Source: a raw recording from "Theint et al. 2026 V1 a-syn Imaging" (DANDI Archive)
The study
Lewy body dementias involve alpha-synuclein aggregates in cortical neurons and impaired visual perception. Thy1-jRGECO1a mice were injected in primary visual cortex (V1) with alpha-synuclein pre-formed fibrils, which seed such aggregates, or a control solution, then imaged awake through a cranial window over the following months. The collection was made to ask how this pathology affects spontaneous and visually evoked activity.

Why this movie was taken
It is one of many recordings, not chosen for what it shows, and may be uneventful. An awake, head-fixed mouse faces a black screen 4 months after injection; the file does not say which injection it got. Two-photon imaging of upper-layer V1; jRGECO1a brightens in neurons and their processes when they fire and does not report aggregates. Left: fluorescence. Right: the same field as rise above each pixel's 30th percentile in this clip, 0% (black) to +73% (white); faint flickering grain is photon noise. 150 frames, 0.4 s apart (four 10 Hz raw frames averaged), 0 to 59.6 s, an excerpt of a 3000-frame recording. 1.1 µm per pixel. Frames are smoothed and rigidly aligned; motion in depth and bleaching are uncorrected; the picture may be rotated or mirrored.

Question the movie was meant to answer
Which cells or processes, if any, change brightness without visual stimulation, when, where and how often?

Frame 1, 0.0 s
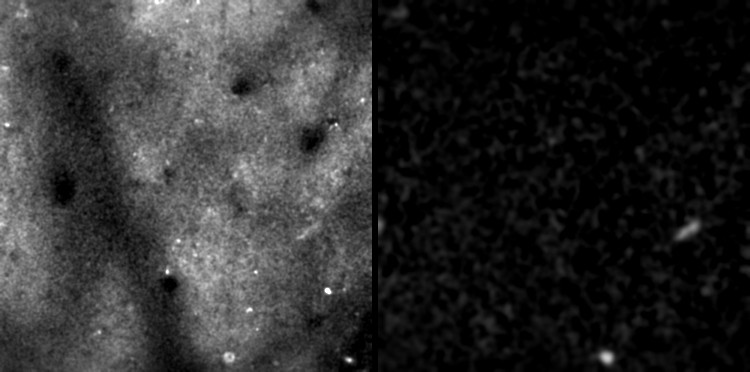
The tissue is the upper layers of primary visual cortex in an awake mouse. Here the dendrites and axons of Thy1-jRGECO1a neurons mingle into a hazy neuropil, crossed by a broad dark band, probably the shadow of an overlying surface vessel. The small dark spots are probably vessels cut across or unlabelled cell bodies. Few somata stand out, so the plane may lie mostly above the layer 2/3 cell bodies, among their apical dendrites; another recording from this mouse shows many more ring-shaped somata. When a neuron fires, voltage-gated channels admit calcium, which binds jRGECO1a and brightens it. In Thy1-jRGECO1a mice the visually evoked signal halves in about 0.11–0.18 s (PMC6181368), so one brief burst can come and go between two frames here. With only a black screen, activity would come from recurrent circuits, thalamic input and arousal. The recording asks which elements fire spontaneously and whether alpha-synuclein pathology alters this, though this mouse's injection is unknown.

As the clip opens, the network is mostly quiet, with two local exceptions above their own baselines: a small ring-shaped profile, probably a soma with indicator excluded from its nucleus, and a short oblique process about 30 µm long, probably a dendrite segment. Whether they began firing before or within this frame cannot be seen. Several bright puncta show no rise, so they are bright at rest, perhaps from jRGECO1a held in lysosomes, as reported in these mice (PMC6181368), or from autofluorescent lipofuscin, and cannot be read as aggregates.

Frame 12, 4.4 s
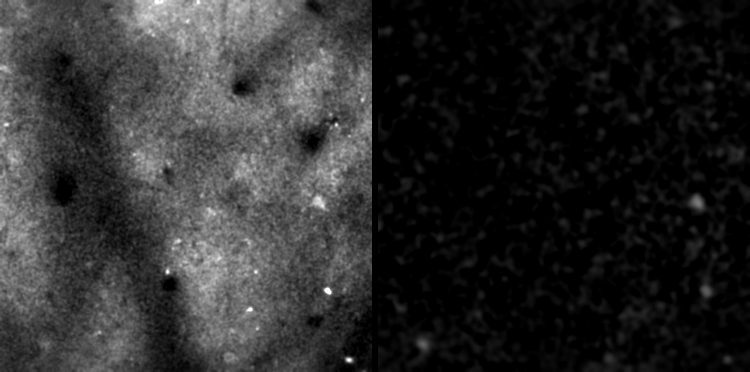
Activity here is sparse and passes between isolated elements, with no sign of the local network firing together. The oblique process is back near baseline by 0.4 s, as expected after a brief burst. The ring-shaped soma dips sharply at 0.4 s, returns at 0.8 s, is brightest at 1.2 s and fades to nearly nothing by 2.4 s, so its neuron probably fired at least two bursts, with calcium partly cleared in between. Its faint ring persists at rest, supporting the soma reading.

A small mid-field profile strengthens from 2.4 s, peaks at 3.6 s and has dropped back by 4.4 s, when a compact profile about 10 µm across lights up roughly 30 µm from the now-silent process. The latter could be a soma or a thick apical dendrite cut across; nothing shows that it belongs to the same cell as the process. Two fainter spots at 4.4 s are less certain. A faint element near the far edge at 2.8 s is also only a candidate. The neuropil sits about 4–5% above its baseline at 1.6–2.0 s and again near 3 s, then falls back by 4.0 s; so weak and diffuse a lift is not convincing shared firing.

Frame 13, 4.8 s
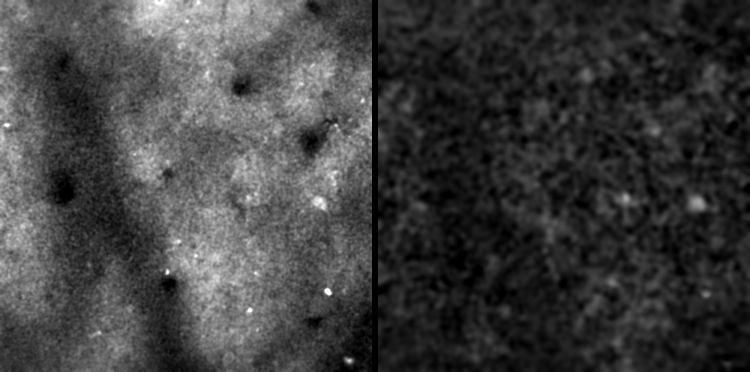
Background neuropil brightens together in this frame, while the compact profile stays active. The rise is diffuse, about 10% across the field, and proportionally as large under the vessel shadow as elsewhere, though it looks weaker there because the rise display damps dim tissue. If neural, it would be many fine dendrites and axons receiving or carrying a shared volley, perhaps from recurrent or arousal-related input. The fine texture of the resting tissue also begins to change here, so a shift in depth is at least as likely, and the two cannot be separated.

Above that lift, a second small profile turns on several cell-widths from the compact one, with hints of short arms that suggest a dendrite or branch point. The compact profile has held its brightness for two frames, so its calcium is probably being sustained by continued firing, although a change in focus could add to it. Three fainter spots and a faint streak mid-field are only candidates. Of the two uncertain spots at 4.4 s, one has faded into the background and the other is barely visible, so neither shows sustained firing.

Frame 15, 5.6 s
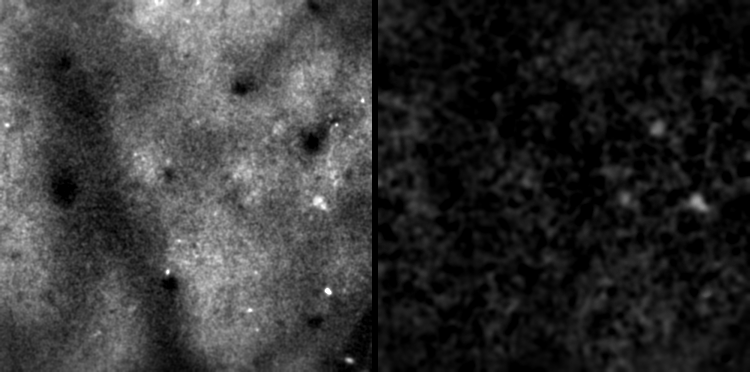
Two elements roughly 80–90 µm apart fire almost together here, the first clear coincidence in the clip, though they could share input or overlap by chance. The small profile that turned on at 4.8 s and one of the faint candidates both peak at 5.2 s. The candidate is now confirmed, and a curved process that seems continuous with it brightens too, so this is probably one neuron's soma or thick dendrite with a branch, calcium entering both as spikes spread. By 5.6 s the process is lost in the background and both profiles have dimmed sharply, suggesting brief bursts.

The compact profile instead dims a little at 5.2 s, then brightens again with a small side lobe. That dip weakens the earlier idea of continuous firing: separate bursts fit better, though the resting tissue texture is changing over these frames, so a depth shift could produce it too. The diffuse neuropil lift is still about 9% at 5.2 s and has fallen by roughly half at 5.6 s, so it spans about a second and coincides with these bursts. Its origin, shared input or movement, stays unresolved.

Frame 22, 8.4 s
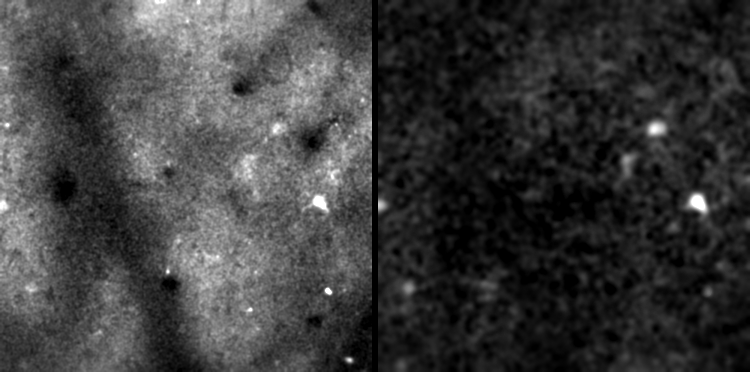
The compact profile's neuron moves from intermittent bursts into sustained firing: it brightens sharply by 6.0 s and stays near the display ceiling through 8.4 s. That outlasts the decay expected after one brief burst, so spikes are probably renewing its calcium faster than pumps clear it. Short arms tapering from it at 6.0 and 6.4 s favour a soma with proximal dendrites over a cut apical dendrite.

The pair that coincided at 5.2 s now separates. The mid-field member is silent by 6.0 s, while the upper neighbour lingers weakly and then strengthens sharply at 8.4 s, so their earlier synchrony was not fixed. A different faint spot near the silent one shows briefly around 6.4 s. Between the pair, a forked element, probably a dendritic branch point, is active from 7.6 s. Elements at the opposite field edge and below it also turn on.

Brightening along the vessel shadow's margin at 6.0–6.8 s coincides with the clip's strongest change in resting texture, so it probably reflects tissue movement or changing vessel calibre, not firing. The neuropil lifts by nearly 9% at 8.4 s without such a texture change, so shared input is possible there.

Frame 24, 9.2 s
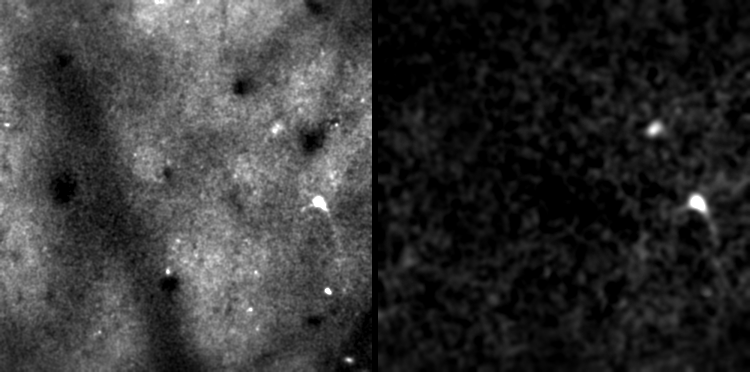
The compact profile's neuron keeps firing, and its activity now shows along a long, thin process. The body stays near the display ceiling, about 3 s after its sharp rise at 6.0 s. The part of the process nearest the body has been faintly raised since about 6.4 s; it is strongest at 8.8–9.2 s, and only at 9.2 s does the distant part stand out too, giving a gently curved process several body-widths long, with a short arm on the opposite side. This strengthens the soma reading. The process is probably a dendrite in which back-propagating spikes open calcium channels, though a thin axon is possible. Electrical spread takes milliseconds, so its gradual appearance does not show a travelling signal. Calcium may have built up there, or a small depth shift may have brought the distant part into focus.

The upper neighbour stays active, with a brief faint tail at 8.8 s. The forked element and the field-edge element fade at 8.8 s and are gone by 9.2 s, consistent with short bursts. The diffuse haze is still present at 8.8 s and halves by 9.2 s while both neurons stay bright, so their firing does not depend on a field-wide lift.

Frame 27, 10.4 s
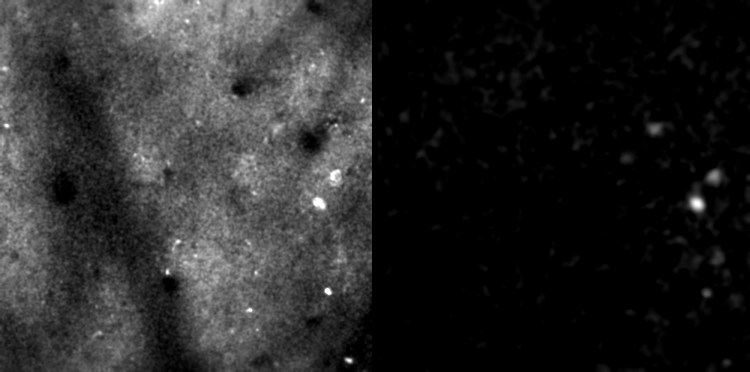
A third neuron joins the active group. It fires abruptly by 9.6 s about 35 µm from the sustained neuron, having shown no clear rise at 9.2 s. In the same frame the upper neighbour reaches its brightest and an element at the tissue edge, close to the ring-shaped soma, turns on, so this is the clearest local co-activation so far. Shared input or recurrent excitation could cause it, but a single overlap cannot exclude chance. The newcomer stays bright at 10.0 s, then fades to a ring with a darker centre, favouring a soma with nuclear exclusion.

The sustained neuron's long process is nearly lost at 9.6 s while its body stays bright. Dendritic calcium may clear faster than somatic calcium, or the process may have left focus.

By 10.4 s the newcomer and upper neighbour dim sharply, the edge element is gone, and the sustained neuron remains brightest but also dips. In this indicator line a drop within one frame fits calcium clearance once a burst stops. Neuropil falls a few per cent below its baseline at the same time without a clear change of texture, so their shared decline could partly be a common fall in activity or in light rather than movement in depth.

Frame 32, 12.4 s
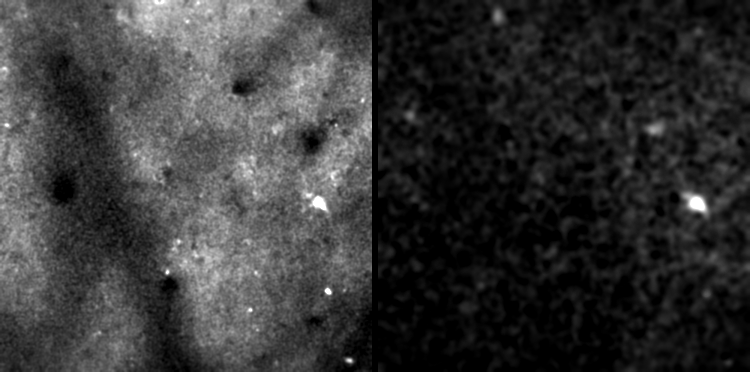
The local group disbands while one neuron keeps firing. The third neuron fades through 10.8 s and is barely above baseline by 11.2 s, so it probably fired one short train whose calcium was then cleared. The sustained neuron stays near the display ceiling throughout, now more than 6 s after its rise at 6.0 s. Repeated spiking probably maintains its calcium, but saturation hides whether this is steady firing or closely spaced bursts. Its tapered corner from 10.8 s fits a soma with a proximal dendrite; a small stub on its opposite side at 12.4 s may be another dendrite or a separate small profile.

The upper neighbour lingers weakly and strengthens modestly at 12.4 s. The forked element that was active around 8 s, just visible at 10.4 s, flares again at 12.0 s and sinks toward the background by 12.4 s, consistent with a second brief burst in the same dendrite. Two distant spots appear at 12.4 s, one beyond the vessel shadow and one at another field edge, but one frame leaves both as candidates.

Diffuse haze also lifts by about 5% at 12.4 s, when the sustained cell's saturated area enlarges too. Shared neuropil input or a depth shift could explain both.

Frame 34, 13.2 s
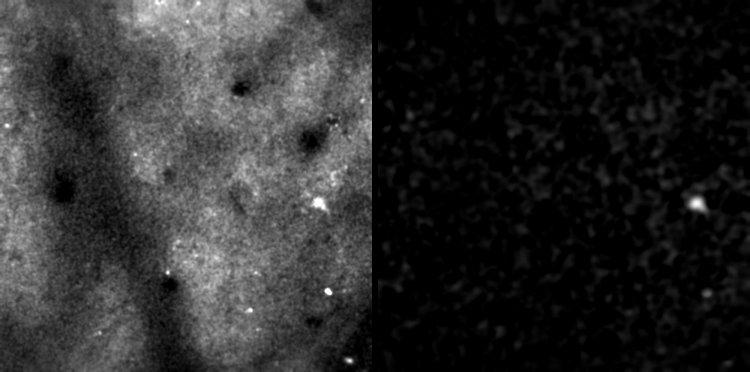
The sustained neuron's calcium dips at last, after more than 6 s near the display ceiling. Its body dims clearly at 12.8 s and is a little lower but still far above baseline at 13.2 s, fitting slower or paused spiking while pumps clear accumulated calcium. Saturation until 12.4 s hides when the decline began. The short stub stands out beside the dimmer body at 12.8 s and is nearly lost by 13.2 s, faster than the body, so it may be a thin dendrite that clears calcium sooner, a separate small element, or a part that left focus.

The upper neighbour fades at 12.8 s and is lost in the background by 13.2 s. Of the two distant candidates at 12.4 s, one is nearly gone a frame later, while the one beyond the vessel shadow persists at 12.8 s and is lost by 13.2 s, so that one probably was a brief burst. Diffuse haze also falls back from about 5% to near baseline by 13.2 s, so a shared change may deepen these declines.

One resting-bright punctum shows a faint rise, as it has on and off since about 4.4 s. Small movement could do this, so it is not clear firing.

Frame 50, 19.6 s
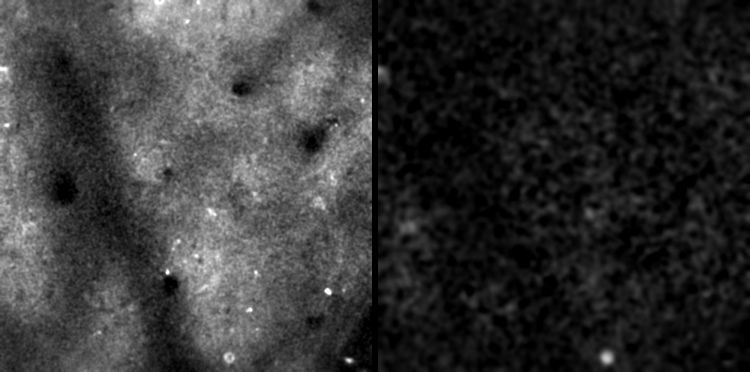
The sustained neuron's long episode ends, and the ring-shaped soma that opened the clip fires again, so activity alternates between known cells rather than spreading. The sustained cell first recovers nearly to the display ceiling at 13.6 s, then falls by 14.0–14.4 s, when the small stub about 16 µm away becomes brighter than the body. That spot could be a separate neuron or one of its dendrites. By 15.2 s the spot has faded and the body is only moderately bright, and by 16.4 s the body is lost, fitting calcium clearance as spiking stops.

The body returns weakly from 17.6 s and reaches a modest peak at 18.8–19.2 s. A mid-field punctum vanishes and reappears over the same seconds, so focus probably contributes, but the punctum is steady when the body peaks, so weak renewed firing is also plausible.

The ring-shaped soma appears at 17.6 s, is bright at 18.0–18.4 s, dips sharply at 18.8 s and peaks again at 19.6 s. Its rim with a dark centre fits nuclear exclusion. These rises and its dip do not follow the neuropil or the punctum, so at least two bursts are likelier than refocusing. A second profile, at the opposite edge at 19.6 s, is only a candidate.

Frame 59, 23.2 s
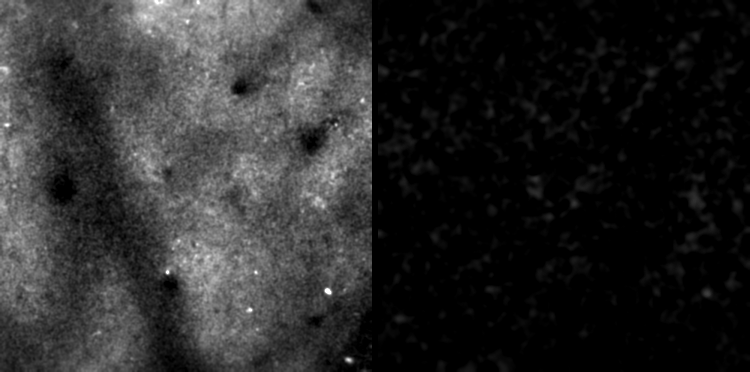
The ring-shaped soma stops firing and the formerly sustained neuron bursts again. The ring falls to about a third of its rise between 19.6 and 20.0 s and is gone by 20.4 s. That is no faster than this indicator's clearance in Thy1-jRGECO1a mice, where the signal halves in under 0.2 s (PMC6181368), so the end of a burst explains it without any loss of focus. The candidate at the opposite edge fades more slowly, while a spot near it peaks at 20.0 s and is gone by 20.8 s.

At 20.8 s the sustained neuron's body lights up again, with its short tapering arms. The mid-field punctum is missing then, so refocusing that restores both cannot explain the rise, and a burst is likelier. The body dims to near baseline at 21.2 s and returns more strongly at 21.6–22.0 s, now with the punctum, so a second burst and a change of focus may both contribute.

Both almost vanish at 22.4 s. Their shared loss suggests a focus shift, but calcium clearance in the neuron could look the same. By 23.2 s most neuropil is slightly below baseline, with no clear firing; a faint oblique streak is only a candidate process.

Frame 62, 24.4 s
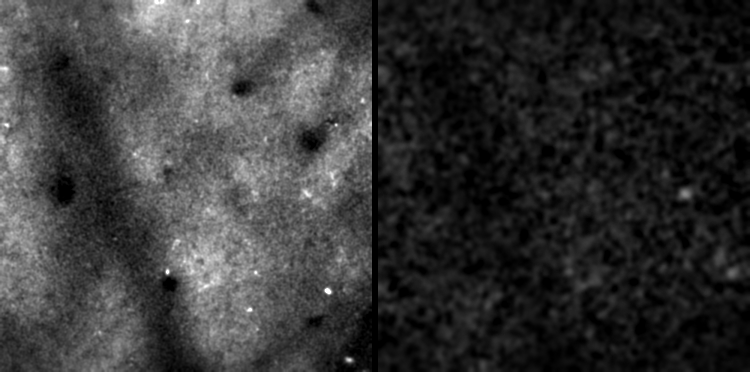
The network is nearly silent for about two seconds, then one small element stands out as the neuropil signal recovers. Through 24.0 s no soma or process holds a clear rise. The faint oblique streak at 23.2 s is not maintained at 23.6 s, so it does not qualify as a firing dendrite.

At 24.4 s the small stub beside the formerly sustained neuron, last bright at 14.4 s, brightens abruptly while that neuron's own body stays near baseline; a weaker spot shows near the tissue edge. Calcium entry during a brief burst could explain the first. Rising without the body favours a separate small neuron or a dendritic branch with its own calcium entry, although a dendrite lying at a slightly different depth from its soma could also come into view alone. A single frame leaves the question open.

The neuropil climbs from below baseline to nearly 7% above it over 23.6–24.4 s. The fine texture of the tissue does not clearly change with it, so a shared rise in neuropil calcium is as plausible as movement, though so weak a lift is not strong evidence of a volley.

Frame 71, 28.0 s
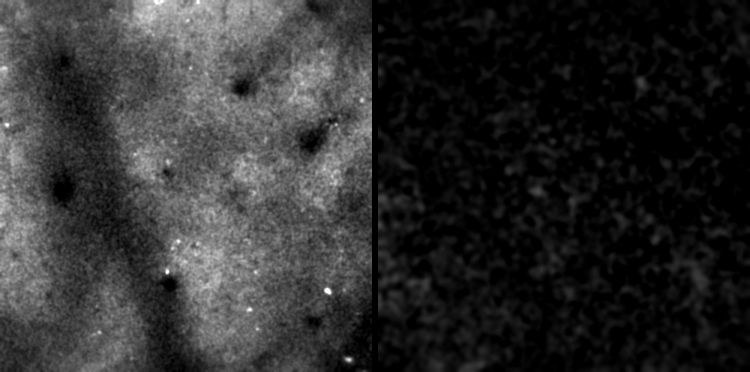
The formerly sustained neuron and its small stub alternate in a short, scattered bout that has faded by 28.0 s. At 24.8–25.2 s the neuron's body, about 16 µm from the stub, brightens while the stub weakens; at 25.6–26.0 s the stub leads again and the body is nearly lost. If they are one soma and its dendrite, small focal shifts could favour each in turn; if they are two cells, they fire in alternation. The weak spot near the tissue edge does not settle this.

The mid-field punctum is up from 24.8 s and lingers to 27.2 s. Its earlier dependence on focus means that it cannot be read as a long burst. At the opposite field border one profile flashes strongly at 25.2–25.6 s and another, farther in, peaks at 26.0 s and fades by 26.8 s; both could be brief bursts, though the border itself is prone to movement. At 27.6 s two or three more small spots show for a single frame, the clearest of them mid-field.

At 28.0 s no element clearly fires, although the neuropil is still slightly above its baseline, so the quiet of the cells is not simply a dimmer field.

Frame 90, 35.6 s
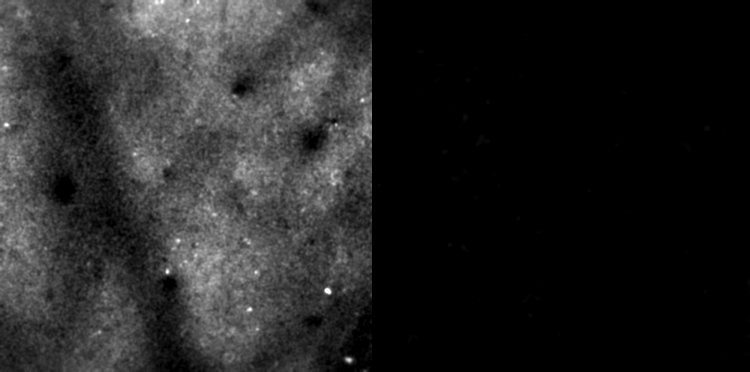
The local network fires weakly and briefly, mostly in two cells already known. The formerly sustained neuron brightens at 28.8 s and again at 33.2–34.0 s, most at 33.6 s, each time for about a second or less and with its tapering proximal dendrite visible. The mid-field punctum is also up at both times, so focus may add to these rises, but their brief, stronger peaks fit short bursts. The ring-shaped soma near the tissue edge rises modestly from 29.2 to 30.8 s and again at 34.4 and 35.2 s. As its changes have not followed neuropil or focus, weak repeated firing is the likelier reading.

The mid-field punctum comes and goes over several seconds without sharp onsets, favouring slow focal shifts over bursts.

At 35.6 s nearly the whole field, even the vessel shadow, falls about 10% for one frame. Dim and bright tissue drop by nearly the same fraction and the fine texture stays the same, which is not what movement in depth would be expected to do. A brief change in the light reaching or leaving the tissue, perhaps through blood absorption, or a shared fall in neuropil calcium could explain it. Any neuron firing weakly now could therefore be missed.

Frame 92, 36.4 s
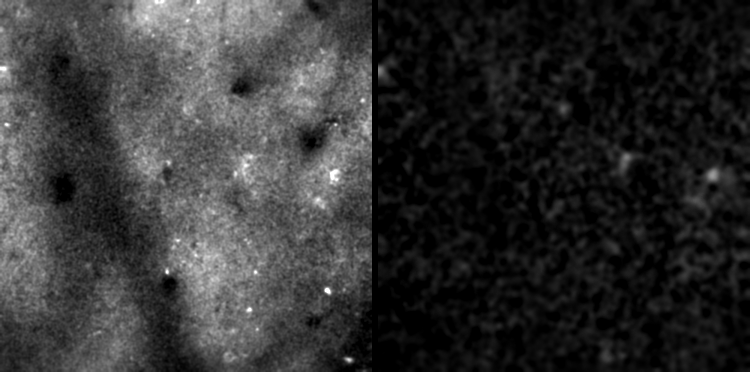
The tissue recovers from its field-wide dimming in two steps, and previously active elements light up as it does. Neuropil partly regains its baseline by 36.0 s and is about 4% above it by 36.4 s. Such a uniform return needs no shared volley, and because the fine texture changes little, it is not clearly a return of the brain to its usual depth either.

At 36.4 s the third neuron, which last fired strongly at 9.6–10.0 s, brightens near the tissue edge, and the mid-field forked element, active near 8 and 12 s, brightens with it; neither was distinct at 36.0 s. A weaker, curved rise lies at the formerly sustained neuron. These are the same structures that fired before and they rise well above the general recovery, so brief calcium entry, perhaps from shared input, is plausible. Local refocusing of this group could produce the same picture, so one frame cannot count as proven co-firing. Two weak edge signals at 36.0 s show no sustained activity.

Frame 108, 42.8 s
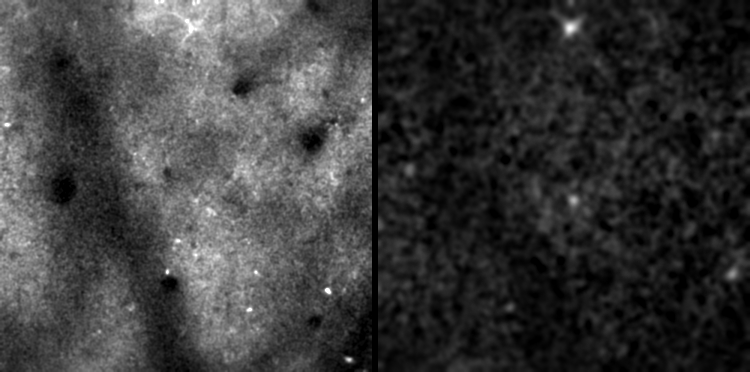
Firing stays sparse and moves between separate neurons, ending with a branched neuron lighting up. The ring-shaped soma near the tissue edge is the most active: it flashes strongly at 37.2 s, stays clear through 38.0 s, returns to its faint resting rim by 38.4 s, and flashes again at 42.0 s for a single frame. At 37.6 and especially 42.0 s the neuropil sits at or below baseline, so these local rises are spike bursts rather than field-wide refocusing.

A profile near the opposite field edge flares at 39.2 s, where a spot also peaked at 20.0 s, so that element probably fires repeatedly too. A small spot near the vessel shadow at 38.0–38.4 s and a weak rise in the formerly sustained neuron's body at 40.8 s are brief. A faint thin process at 40.8 s is only a candidate.

At 42.8 s a star-shaped element rises strongly, with long arms visible. It is probably a soma with dendrites, or a dendritic branch point, taking in calcium during a burst. The neuropil lifts about 8% in the same frame and two weaker spots appear, but the tissue texture does not shift, so a shared input reaching this neuron and the neuropil is plausible, though one frame cannot prove it.

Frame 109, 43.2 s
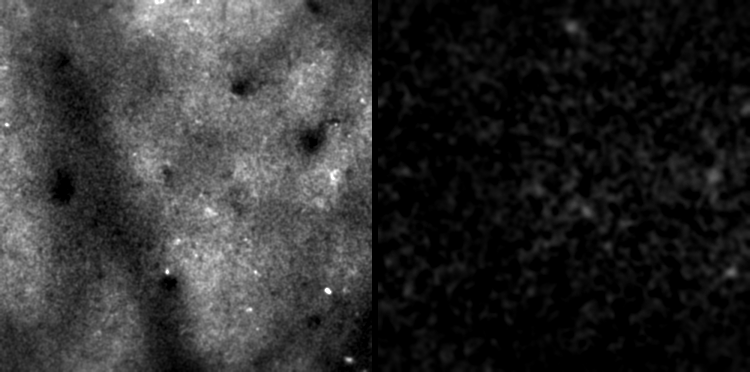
The branched neuron's signal collapses within 0.4 s, as expected if its burst has ended. In Thy1-jRGECO1a mice the evoked signal halves in 0.11–0.18 s (PMC6181368), so the fall of the star-shaped element to about a third of its rise, and the loss of its thin arms, need no tissue movement. The neuropil drops with it, from about 8% to 2% above baseline, while the tissue texture stays the same. The lift and the burst thus began and ended together, which fits one brief shared event, although a single coincidence is weak evidence.

One mid-field punctum is lost and its neighbour, unchanged in brightness, now stands alone, so this is not a signal moving through tissue. Near the tissue edge a ring-shaped profile becomes distinct with a modest rise; it lies where the third neuron fired at 9.6 s, not at the lower ring-shaped soma, which is silent. Its gain as the neuropil falls allows weak firing, but local refocusing could also reveal it. The lower edge spot persists, only dimmer.

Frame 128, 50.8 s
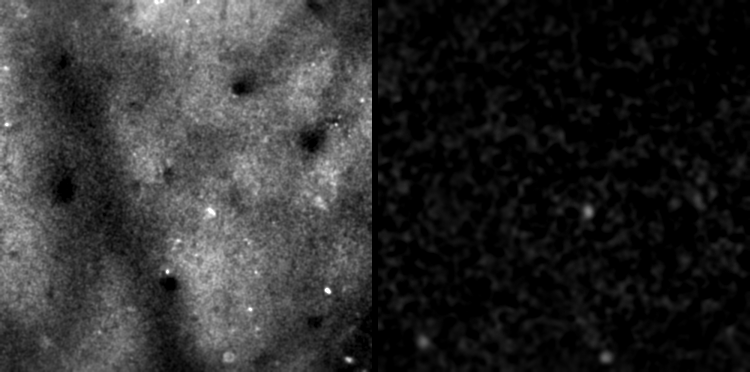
The ring-shaped soma near the tissue edge fires a train of bursts while the rest of the local network stays quiet. Its profile is just visible at 47.2 s without a clear rise. It brightens by 48.4 s, dips at 48.8 s, holds a steady rise through 50.0 s, flashes to its strongest at 50.4 s and is clearly dimmer at 50.8 s. The surrounding neuropil is at or below baseline for most of this, so spiking followed by calcium clearance is likelier than refocusing. Its rim remains sharp at 50.8 s while the rise shrinks, which also fits falling calcium.

Earlier, the formerly sustained neuron brightens briefly at 43.6 s. The paired mid-field puncta are bright together at 44.0 s and one recurs at 45.6–46.0 s, with two short diffuse neuropil lifts at the same times; they are absent at 48.4–49.6 s, and one is back at 50.8 s. Focus or shared input could link them. The oblique process seen at the start of the clip shows faintly at 48.8–49.2 s. A small mid-field spot peaks at 47.6 s, where one also flashed at 27.6 s. Another spot, beyond the vessel shadow, peaks at 50.4 s with the ring-shaped soma, perhaps by chance.

